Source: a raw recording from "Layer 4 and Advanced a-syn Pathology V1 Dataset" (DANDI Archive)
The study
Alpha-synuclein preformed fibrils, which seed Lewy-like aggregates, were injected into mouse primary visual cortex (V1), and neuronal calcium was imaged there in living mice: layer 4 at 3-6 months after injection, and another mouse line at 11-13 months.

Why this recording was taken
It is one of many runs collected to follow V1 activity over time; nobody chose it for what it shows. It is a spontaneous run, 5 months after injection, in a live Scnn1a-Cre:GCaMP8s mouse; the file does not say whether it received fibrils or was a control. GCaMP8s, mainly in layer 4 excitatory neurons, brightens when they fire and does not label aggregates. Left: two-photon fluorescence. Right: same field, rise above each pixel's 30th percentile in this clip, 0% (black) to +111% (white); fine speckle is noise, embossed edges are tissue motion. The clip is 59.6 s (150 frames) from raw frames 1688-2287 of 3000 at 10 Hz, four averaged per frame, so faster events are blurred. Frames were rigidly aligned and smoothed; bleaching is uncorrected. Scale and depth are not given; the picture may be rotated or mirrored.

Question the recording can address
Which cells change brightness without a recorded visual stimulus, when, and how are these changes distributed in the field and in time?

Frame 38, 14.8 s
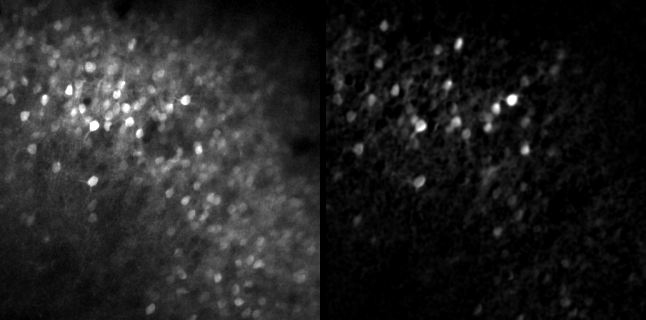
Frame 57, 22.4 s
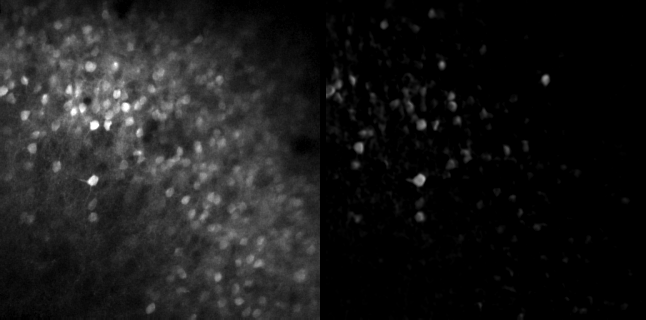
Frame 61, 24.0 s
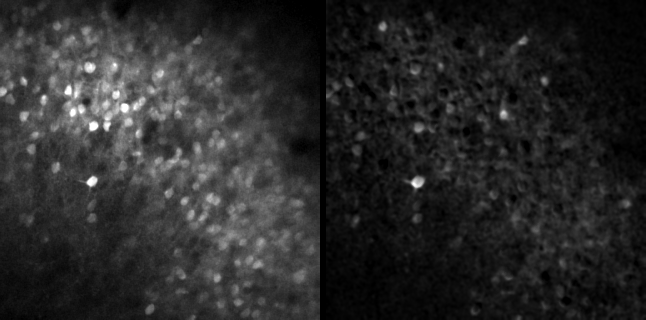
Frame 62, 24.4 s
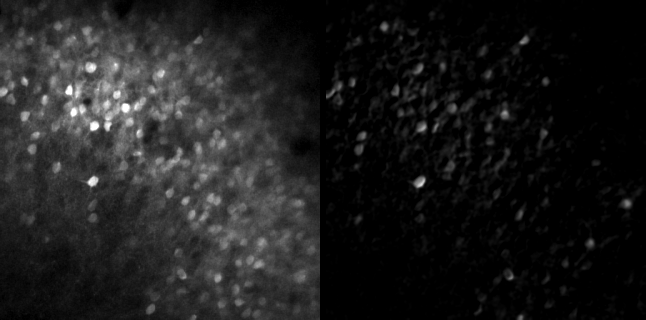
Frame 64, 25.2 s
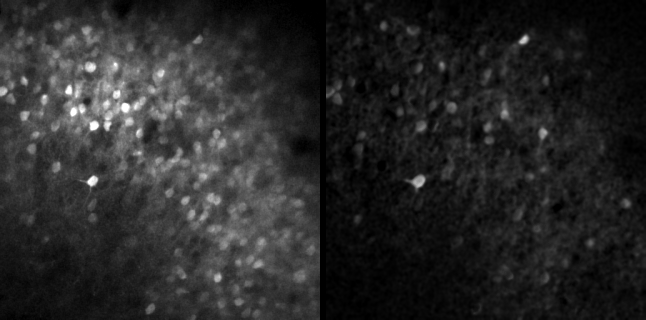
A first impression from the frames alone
Much the same set of layer 4 neurons appears active twice, about 10-14 s apart: a candidate recurring ensemble. My notes treated the cluster row (about 10-18 s) and the stacked group (about 28-30 s) as different subsets. By position in the close-ups, at least six responding cells match. Three row members, the vessel-side neuron and two neurons beyond the gap are raised at 14.8-18.4 s, mostly low at 22-25 s, and raised again at 28.4-30.4 s. This weakens the notes' picture of free cell-by-cell turnover. It would fit a recurrently connected or commonly driven group that reactivates spontaneously. Spontaneous ensembles are known in V1, so the general phenomenon is not new. Identity was matched by eye, and two occurrences are few. A return to the same imaging depth could make the same cells look responsive.

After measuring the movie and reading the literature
Nine neurons light up, fade and return
In one mouse, 9 of the 37 visual-cortex neurons that were bright during an 8-second spell faded and brightened again about 12 seconds later, but most did not return and slight tissue movement may have contributed.

Two things count against a strong reading. When texture from a distant, nearly cell-free corner is regressed out, the recurrence in the patch vanishes (0.30 to 0.00 with two components), and no depth reference exists to say whether that texture reports movement or activity. And when allowance is made for choosing the patch and the windows, the result is marginal: the reader's patch just exceeds the best of 25 shuffles, a gridded search does not (p=0.08).

The sighting itself is correct. Of 37 neurons bright at about 11-18 s, 14 are bright again at 28-30 s, and 9 of those clearly faded in between. Six of the nine are the cells named: three in the row, one beside the vessel, two beyond the gap. Eight of the nine were checked for position and are the same cells, within 0.42 px. Three of the six return at 81-100% of their first brightness, two at half and one at a fifth.

It is a minority, though. Twenty-three of 37 are not bright the second time, 13 of 27 in the second spell are new, and over all cells the second spell resembles the frames just before it more than the first spell (0.50 against 0.25). The disappearance and return is confined to the 19-cell patch; the other 140 active cells do not show it. Late in the clip some members rise again while three of the six stay dark. Turnover and partial return coexist.

Whole cell bodies brighten by up to 1.2-fold, one with its process, and an obvious plane change later alters other cells and mostly dims them. That favours real firing. Against it, texture and residual shifts are also more alike between the two spells than with the interval, and some movement-trained components separate them in the same way. Movement probably contributes; I put it at 0.2 as the main cause, chance overlap of real activity at 0.3, and true partial co-reactivation at 0.5. Why the cells would fire together is untested, and fibril treatment is unknown.

A patch search of the other movies found interrupted returns beyond shuffles in 3 of 5, including the grating run, so this clip is not special. Recurring groups with kept and replaced members are known in mouse visual cortex layer 2/3 (PMC8376248); what would be new is only a layer 4-line example, in one mouse, seen twice. The record does not report it.

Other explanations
1. Chance overlap of real, slow, independent activity, chosen by eye: about 0.3. For: one pair of windows; selection-corrected patch test is marginal; A-R is at the 98.5th percentile of same-lag pairs, not unique. Against: overlap 14 versus 6.3.

2. Tissue displacement or return to the same depth as main cause: about 0.2; as a contributor, likely. For: texture outside cells recurs (A-R 0.23, A-gap 0.05; nearly cell-free lower left 0.18, 0.09, but gap-R 0.22), where a no-motion soma simulation gives -0.03; residual shift pattern A-R 0.45, A-gap -0.07; structure A-R 0.988, A-gap 0.980; background PC2 and PC3 separate A and R from the gap (22.2 and 12.1 vs -6.7; 10.3 and 10.0 vs -7.3), as do two axes trained on moving frames (11.5 and 11.9 vs 1.7; 14.8 and 10.6 vs -2.7); regressing distant texture removes the recurrence. Weakly changing cells also repeat (rho 0.40 with a shared reference, 0.17 without). Against: main movement component flat across A, gap, B, R (-20 to -22); lower-left texture score is higher in frames 1-20 (7.6) and 118-124 (8.4) than in R (6.2), while the cells are dark; whole-soma gains are too large and one-sided. Texture may itself carry dendrite and neuropil activity.

3. Different cells mistaken as one: rejected for 8 cells.

4. Activity that never stopped: true of 5 of the 14 overlapping cells (e.g. (181,92), (126,94)), rejected for the 9.

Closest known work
Nearest: PMC8376248 (opened, keyword passages), Long-term stability of cortical ensembles. Same: groups of co-active neurons in awake mouse visual cortex during spontaneous activity, tested against circular shifts, with some members kept and others replaced. Differs: layer 2/3, whole sessions over weeks, many activations. Left as new here: at most a layer 4-line example, two episodes, one mouse, one minute.
PMC8643497 (opened, passages): striatal fibril mice, S1 layer 2/3; more spontaneous activity, and higher pairwise correlation during whisking but not when stationary. Differs in area, layer, injection; no recurring set in the passages read.
PMC7318612 (opened, passages): z-motion alters ROI brightness in mouse V1 boutons; same artefact as rival 2, in much smaller structures.
PMC6737089 (abstract only, not opened): neuronal avalanches in auditory layers 4 and 2/3.

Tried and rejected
Background similarity with an ordinary high-pass (r=0.93 with cell similarity) was inflated by halos of active cells; masked filtering still gave 0.85, and the no-motion simulation 0.69 overall (0.23 lower left), so that coefficient alone is not diagnostic. 
Regressing whole-field background components: A-R falls to 0.04 with one, -0.07 with two (both still above shifted null), -0.39 with three; these also carry cell signal. 
Whole-clip overlap search, unrestricted lags: not significant (p=0.98), null inflated by wrap-around joining first and last frames. Lag-limited version was significant in all 6 movies but did not choose A-R in main, and a planted recurrence raised the score only from 1.77 to 2.29 at another pair; so it is an insensitive detector and neither result is relied on. 
Global A-R correlation tests (p<0.005) use windows chosen after looking. 
Raw data handling: four-frame averaging, smoothing and the 30th-percentile baseline cannot make a cell rise twice, and the left panel was used; averaging hides fast timing. Rigid alignment leaves depth uncorrected, which could contribute. The 59.6 s excerpt of a 300 s run limits the view to two episodes. Bright pixels clip at the display maximum, so peaks of the brightest cells are underestimated; (121,129) shows a ring-shaped difference.

